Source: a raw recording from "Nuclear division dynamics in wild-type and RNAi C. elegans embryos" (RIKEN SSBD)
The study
A collection of 3D time-lapse DIC recordings of early C. elegans embryos, either wild type or with one gene silenced by RNAi, made to measure nuclear division dynamics.

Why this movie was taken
It is one of several wild-type (N2) recordings in the collection, which can serve as a reference for the RNAi embryos; no gene is silenced and no treatment is stated. It was not chosen for what it shows and may be uneventful. Imaging is label-free DIC, so there are no fluorescent markers and grey levels do not report any molecule. The six panels (three by two, in reading order) are six focal planes of the same embryo, 3.5 µm apart, not six embryos; a nucleus can pass from one panel to the next. Scale 0.158 µm per pixel. 180 frames, 40 s apart, 0 to 119.3 min; zero is the start of recording, and time since fertilisation is not recorded. Anterior is not marked. No structure is labelled in the frames. Each frame was shrunk and divided by its median brightness, so overall brightness cannot be compared between frames. One frame is missing and appears black. Anything between or outside the six planes, or faster than 40 s, can be missed.

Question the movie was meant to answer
When, where and in what manner do nuclei divide in this unperturbed early embryo over the recorded period?

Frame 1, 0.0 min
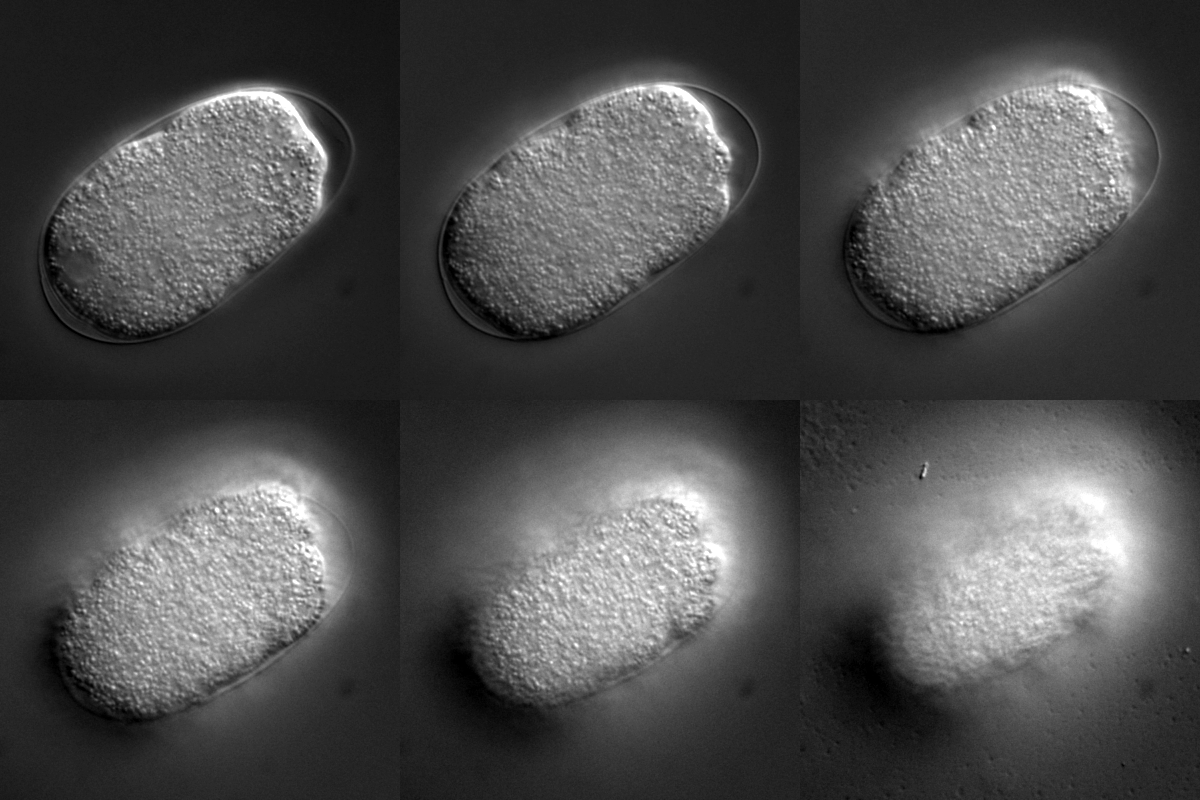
This is a single-celled C. elegans zygote inside its eggshell, its cytoplasm packed with yolk and lipid granules that give DIC its texture. Nuclei and spindles exclude these granules, so they appear as smooth clearings. In wild-type zygotes, the fertilised egg completes meiosis, and sperm-derived centrosomes then help polarise the cortex. Actomyosin flows toward the future anterior and PAR proteins separate into opposing domains. The maternal and paternal pronuclei form, meet and enter a shared mitosis, whose posteriorly displaced spindle produces a larger AB and a smaller P1. Later divisions differ in timing and orientation between lineages. This recording follows that programme without gene silencing, as a reference for RNAi embryos.

At present the embryo is undivided: no furrow crosses any focal plane, and no sharply bounded pronucleus is evident. Shallow indentations at the end beside the wide eggshell gap suggest a contractile cortex, while the opposite end is smoother. A faint granule-poor patch near that opposite end, in the first plane, could be a forming pronucleus or the region around the sperm centrosomes, but one frame cannot settle this. The likely stage is around the end of meiosis or the start of polarisation. If the ruffled end is anterior, the patch marks the posterior, which the first division should test.

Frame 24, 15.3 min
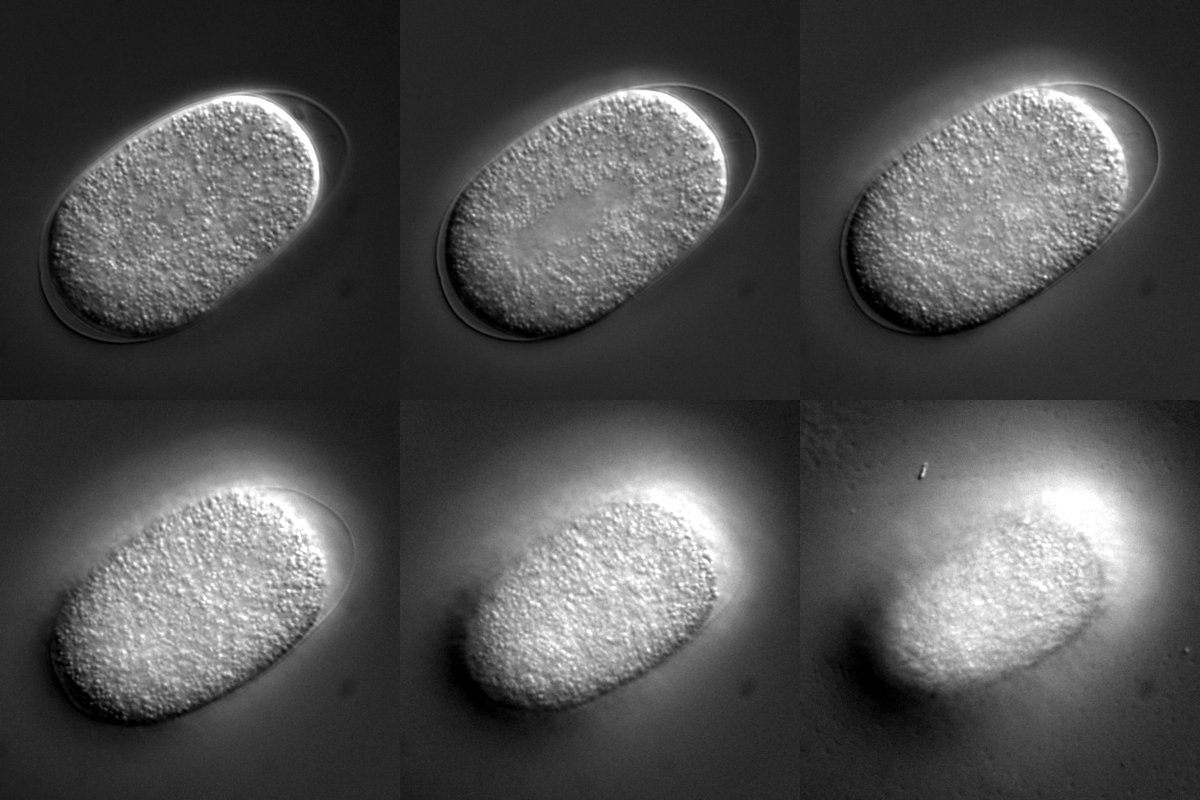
The zygote has brought its two pronuclei together and built the first mitotic spindle. By 5.3 min a pronucleus lies at the end where I noted the faint patch, another sits in the opposite half, and a deep furrow pinches between them. This is pseudocleavage, an actomyosin contraction during polarisation: it relaxes by 10 min without dividing the cell, and the ruffled cortex smooths too.

The far pronucleus, probably maternal, crosses much of the cell between 5.3 and 8.0 min to meet its partner. In other work, dynein carries it along sperm-aster microtubules, so the meeting site supports the patch end as posterior. The pair then moves more slowly to the centre by 12.7 min.

Now the round pronuclear outlines are gone, replaced by an elongated granule-free zone along the long axis, with granules radiating around its ends. Nuclear envelopes have therefore broken down and a spindle has formed, probably around metaphase; chromosomes are not resolved, and no cytokinetic furrow has begun.

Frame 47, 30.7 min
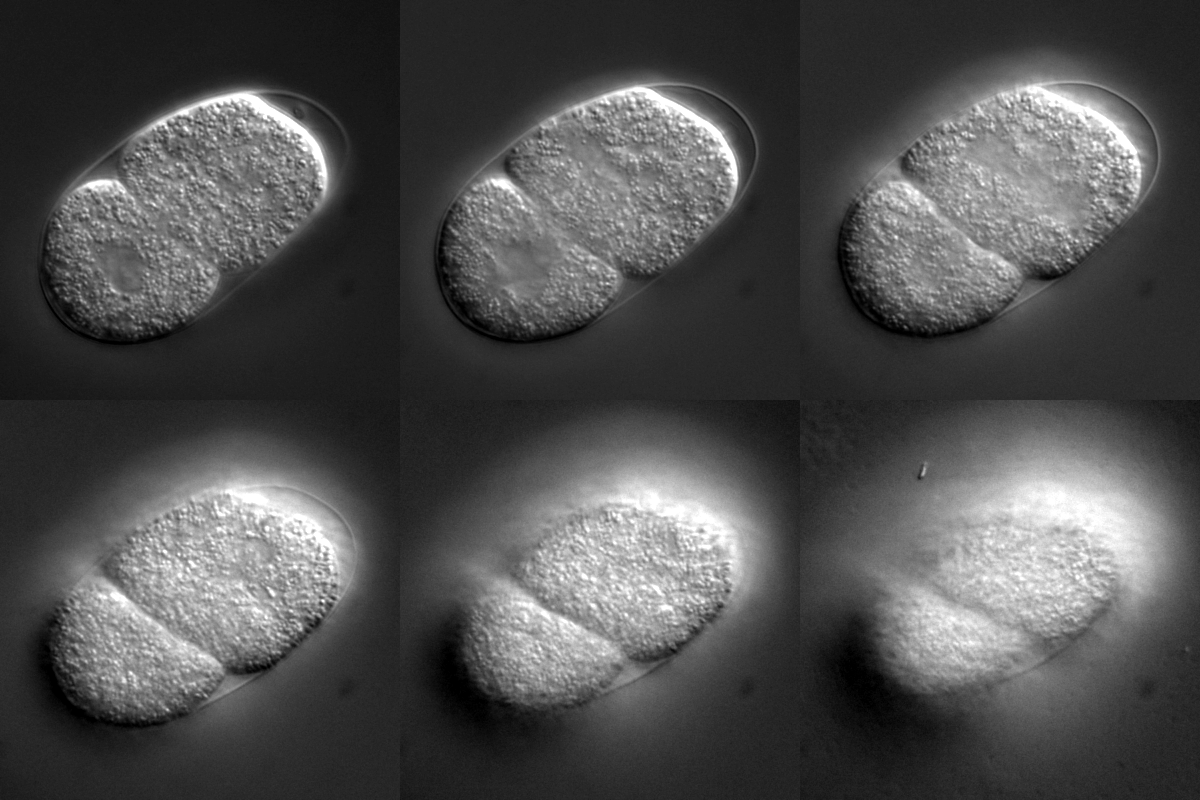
The zygote divides unequally, and its daughters now enter mitosis one after the other. Between 15.3 and 18.0 min a furrow cuts across the long axis, leaving a smaller cell at the patch end. That end is therefore posterior, as suspected: the smaller cell is P1, the larger AB. Known work attributes the offset to stronger cortical pulling on the posterior spindle pole.

Each daughter rebuilds a nucleus by 20.7 min, and these swell into large, round clearings by 28.0 min. Granules radiate around AB's, consistent with growing centrosomal asters.

By 30.7 min AB has lost its nuclear outline and holds an elongated clear zone lying obliquely across the embryo's axis, so its spindle is probably in metaphase or early anaphase. P1's clearing persists but is angular and less sharply bounded, suggesting envelope breakdown is beginning or recent. AB leads; elsewhere this lag is linked to more PLK-1 in AB and a replication checkpoint delaying P1. Neither cell has a cleavage furrow yet.

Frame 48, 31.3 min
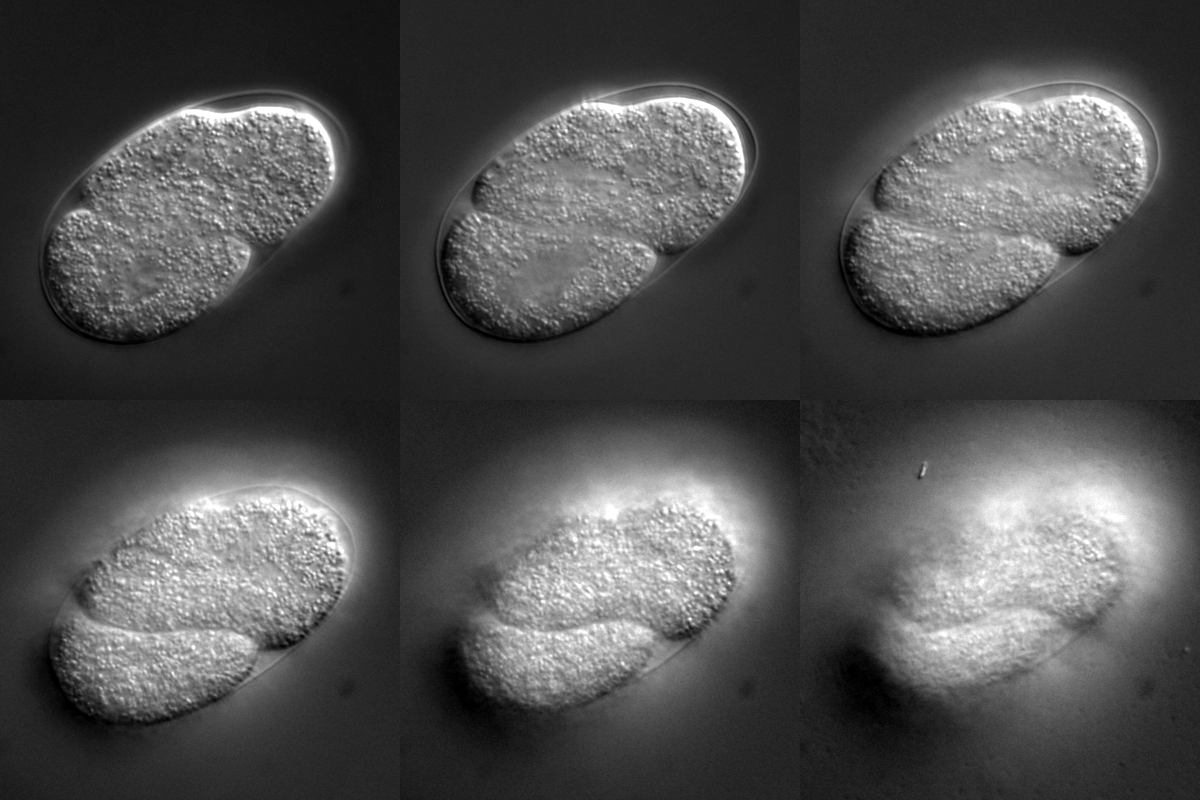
AB enters anaphase, and its lengthening reshapes the whole embryo within one 40 s interval. Its granule-free spindle zone has stretched and turned toward the long axis, and one end of AB has slid along the eggshell past P1. The AB–P1 boundary, previously steep across the embryo, is now strongly slanted, and P1 is squeezed toward the opposite side. An elongating spindle in a confining shell probably drives this skew, with cortical flows perhaps helping.

A shallow indentation has appeared on AB's free side, near the spindle's middle, in the upper focal planes. This is probably the start of the cytokinetic furrow, placed by signals from the midzone and asters.

In normal development, the AB daughter pushed posteriorly becomes ABp and marks dorsal, so the side it slides along should be dorsal.

P1's angular nuclear clearing has become a smoother, elongated zone roughly along the embryo's long axis. Its envelope has probably broken down and its spindle is assembling, still behind AB.

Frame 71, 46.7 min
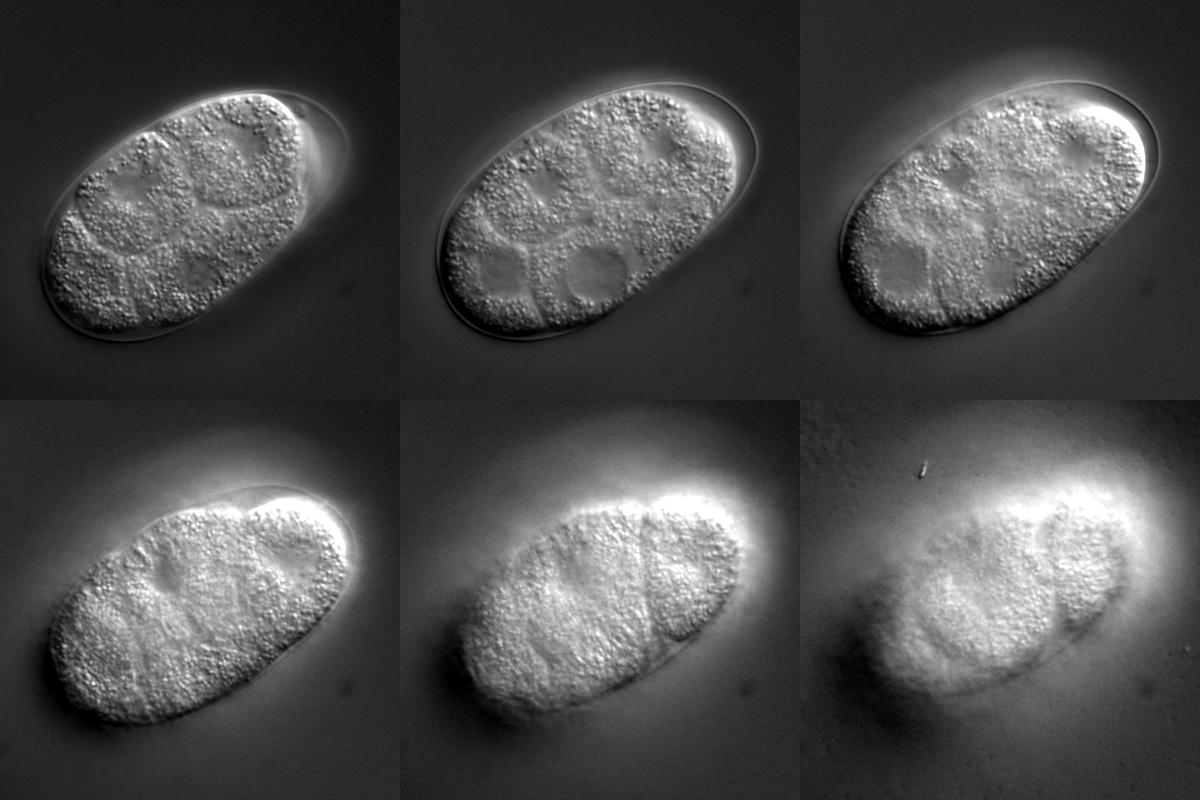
The embryo reaches the four-cell stage, and both AB daughters then divide again ahead of P1's daughters. AB's furrow has separated anterior ABa from ABp by 34.0 min, when P1 is only notched. P1 has split by 36.7 min into EMS and smaller, posterior P2. ABp sits opposite EMS, supporting the dorsal side I proposed.

Nuclei re-form and swell until about 41 min. By 46.7 min, each AB-derived territory has small granule-poor clearings in both upper and deeper planes, instead of one large nucleus. ABa and ABp have therefore probably reached late anaphase or telophase on spindles running largely through depth, the left–right axis. Furrows seen face-on would not appear as lines, so finished cytokinesis is uncertain.

Their boundary lies farther anterior in deep planes than in shallow ones, consistent with the known chiral skew, in which left daughters shift anteriorly through actomyosin-dependent torque. EMS and P2 keep large, round nuclei, so they have not yet entered open mitosis.

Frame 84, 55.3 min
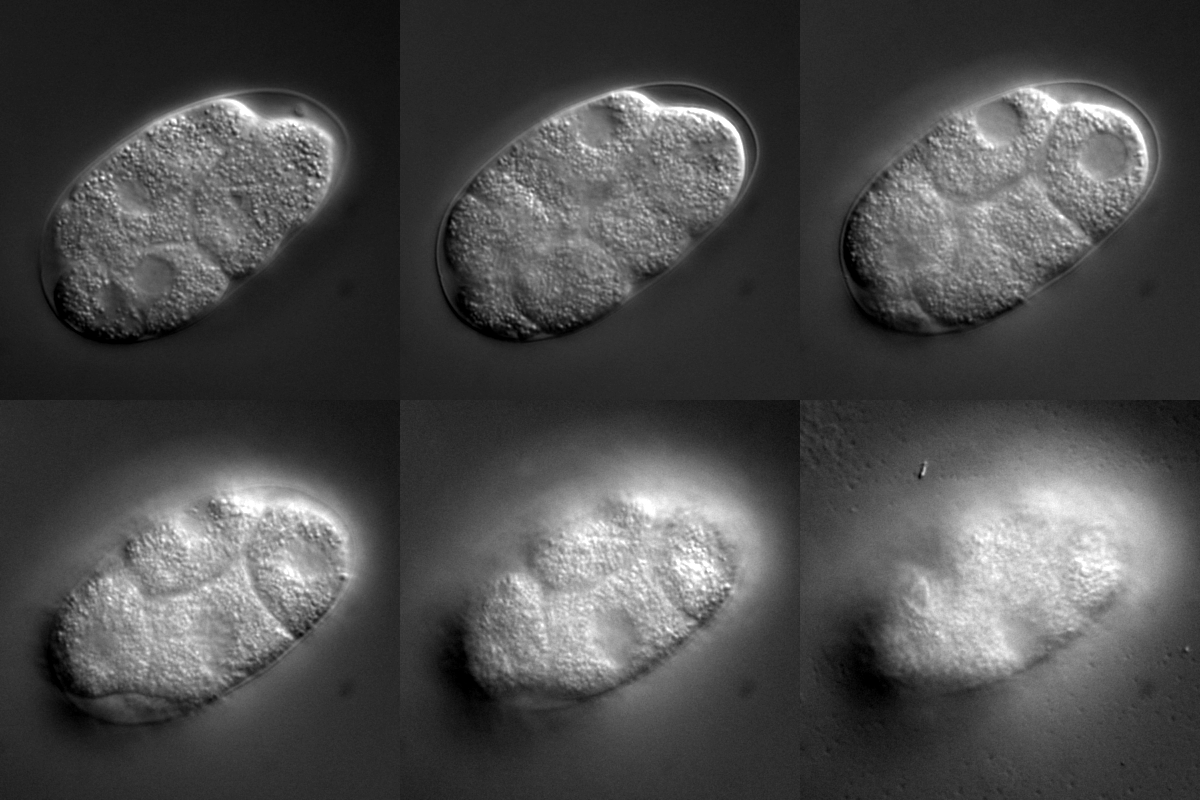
The embryo passes from four to about eight cells as EMS and then P2 divide after the AB daughters. Round nuclei re-form anteriorly and dorsally with distinct borders between them, confirming that the paired clearings at 46.7 min were sister nuclei on depth-directed spindles. From 48.0 min a notch deepens between the anterior and dorsal cells, probably ABal and ABar, extending the earlier chiral skew. ABp's deeper daughter, probably ABpl, shifts toward the ventral side, while EMS and P2 come to occupy the shallow planes. This suggests that the embryo also rolls about its long axis.

EMS loses its nuclear outline at 48.0 min and holds a clear zone stretched along the long axis by 49.3. A ventral furrow separates MS from the more posterior E by 50.7 min, and E's small nucleus is sharp in the shallowest plane by 55.3. In normal embryos, contact with P2 sends Wnt and Src signals that orient EMS's spindle and specify E as gut founder (PMC11030239).

P2's clearing elongates across several planes at 52.7 min. By 54.0–55.3 min a large posterior cell with a hazy clearing lies deep and a smaller one lies shallow, beside E. They are probably C and the germline cell P3, from an unequal division directed largely through depth.

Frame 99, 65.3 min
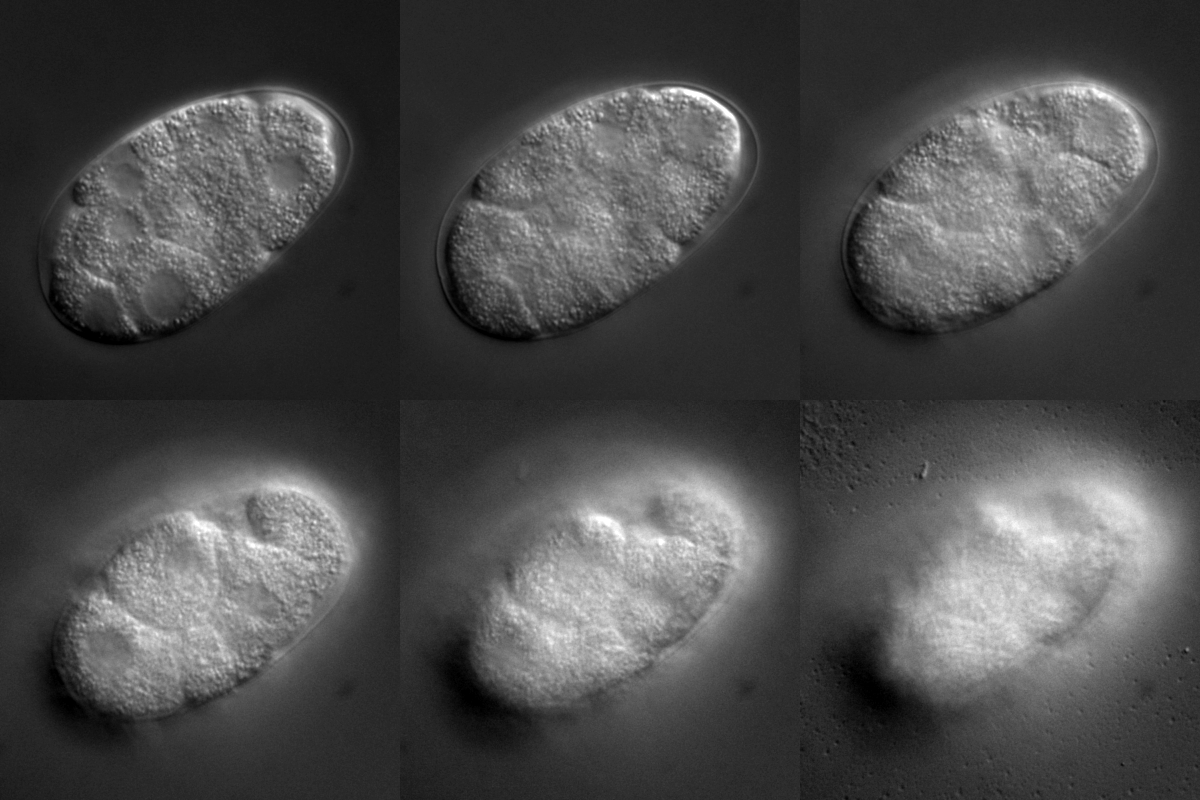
The embryo carries its four AB granddaughters through the next near-synchronous division while MS, E, C and P3 mostly remain in interphase. The AB granddaughters keep large round nuclei until about 60 min, lose most of their outlines by 62.0 min, and show new borders and surface notches by 62.7–64.0 min. That is about 16 min after ABa and ABp divided. Two neighbouring dorsal clearings at 65.3 min are probably sister nuclei. Their near-synchrony matches the shared AB clock known from other work.

In deeper planes a border stands out by about 57 min between the posterior cell and a more ventral cell with a clear nucleus. Followed back, these are probably C and ABpl, so the border marks neighbours from different lineages pressing together, not a new division.

The shallowest plane keeps the smaller P3 at the posterior end with E beside it. E's nucleus blurs around 60–61 min, then is round and sharp again by 62.0 min and larger by 65.3, so it probably shifted through depth without dividing. P3's nucleus sharpens over the same minutes, and C keeps one broad nucleus in the deep planes. Eight AB cells plus MS, E, C and P3 make about twelve, though not all can be counted.

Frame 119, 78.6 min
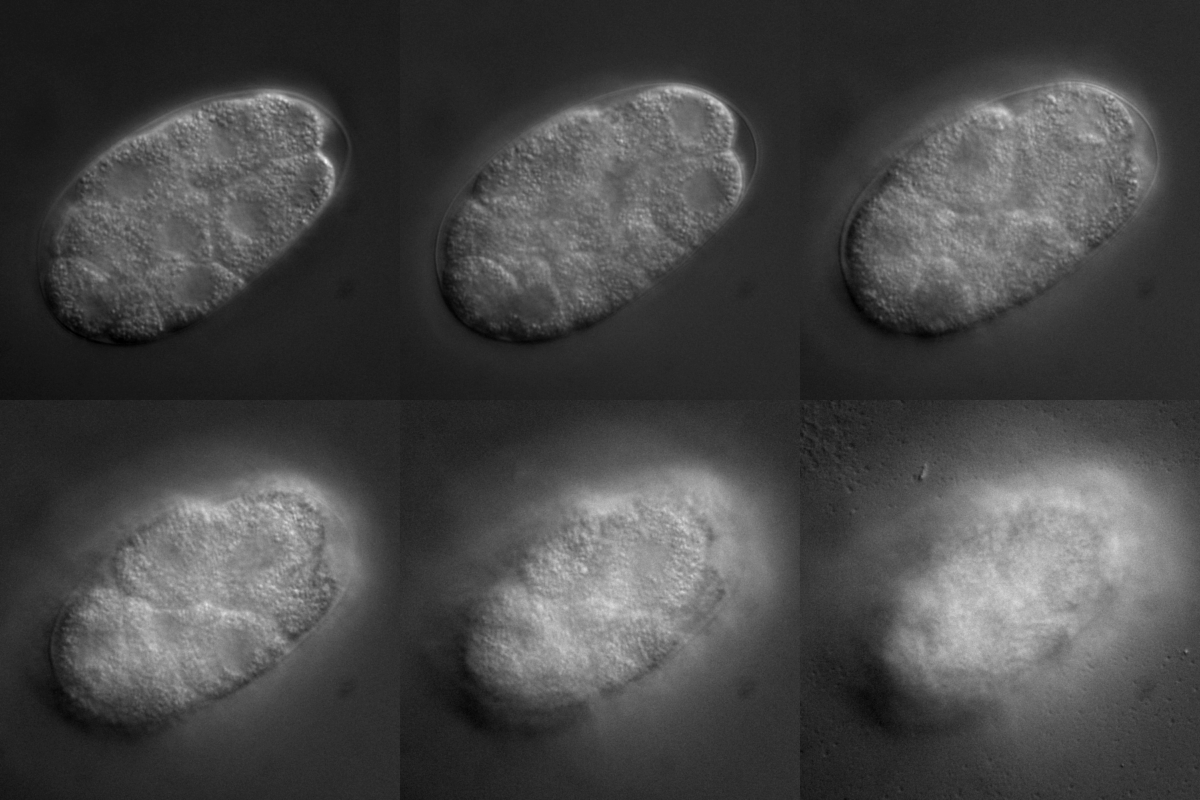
The embryo divides its endomesodermal founders while the AB descendants rest in interphase. E, in the shallowest plane, rounds up and loses its nuclear outline by about 68 min. A clear zone stretches along the embryo's long axis at 69.3–70.0 min, and a furrow separates Ea from the more posterior Ep by 70.7. Beside it a new border appears at about 70 min, and a nucleus lies on each side by 73.3–74.0, so MS has probably divided into MSa and MSp almost together with E.

The deep posterior cell, probably C, shows one large round nucleus until about 72 min. Its outline is gone by 74.0, and a border crosses its territory by 74.7–76.0 min, so it has probably divided a few minutes after E. P3's nucleus stays visible at the posterior end until about 78 min, in keeping with the slow germline clock. The small clearing in the third plane at 76.6–78.6 min is probably Ep's nucleus lying deeper than before.

The AB descendants regrow round nuclei by about 74 min. An anterior notch opens from 70.0 min with a nucleus on each side, so it probably marks neighbours resettling along an existing border. By 78.6 min many AB clearings remain broad but have softer edges. AB rounds have come about 15–16 min apart, so those cells are probably near mitotic entry.

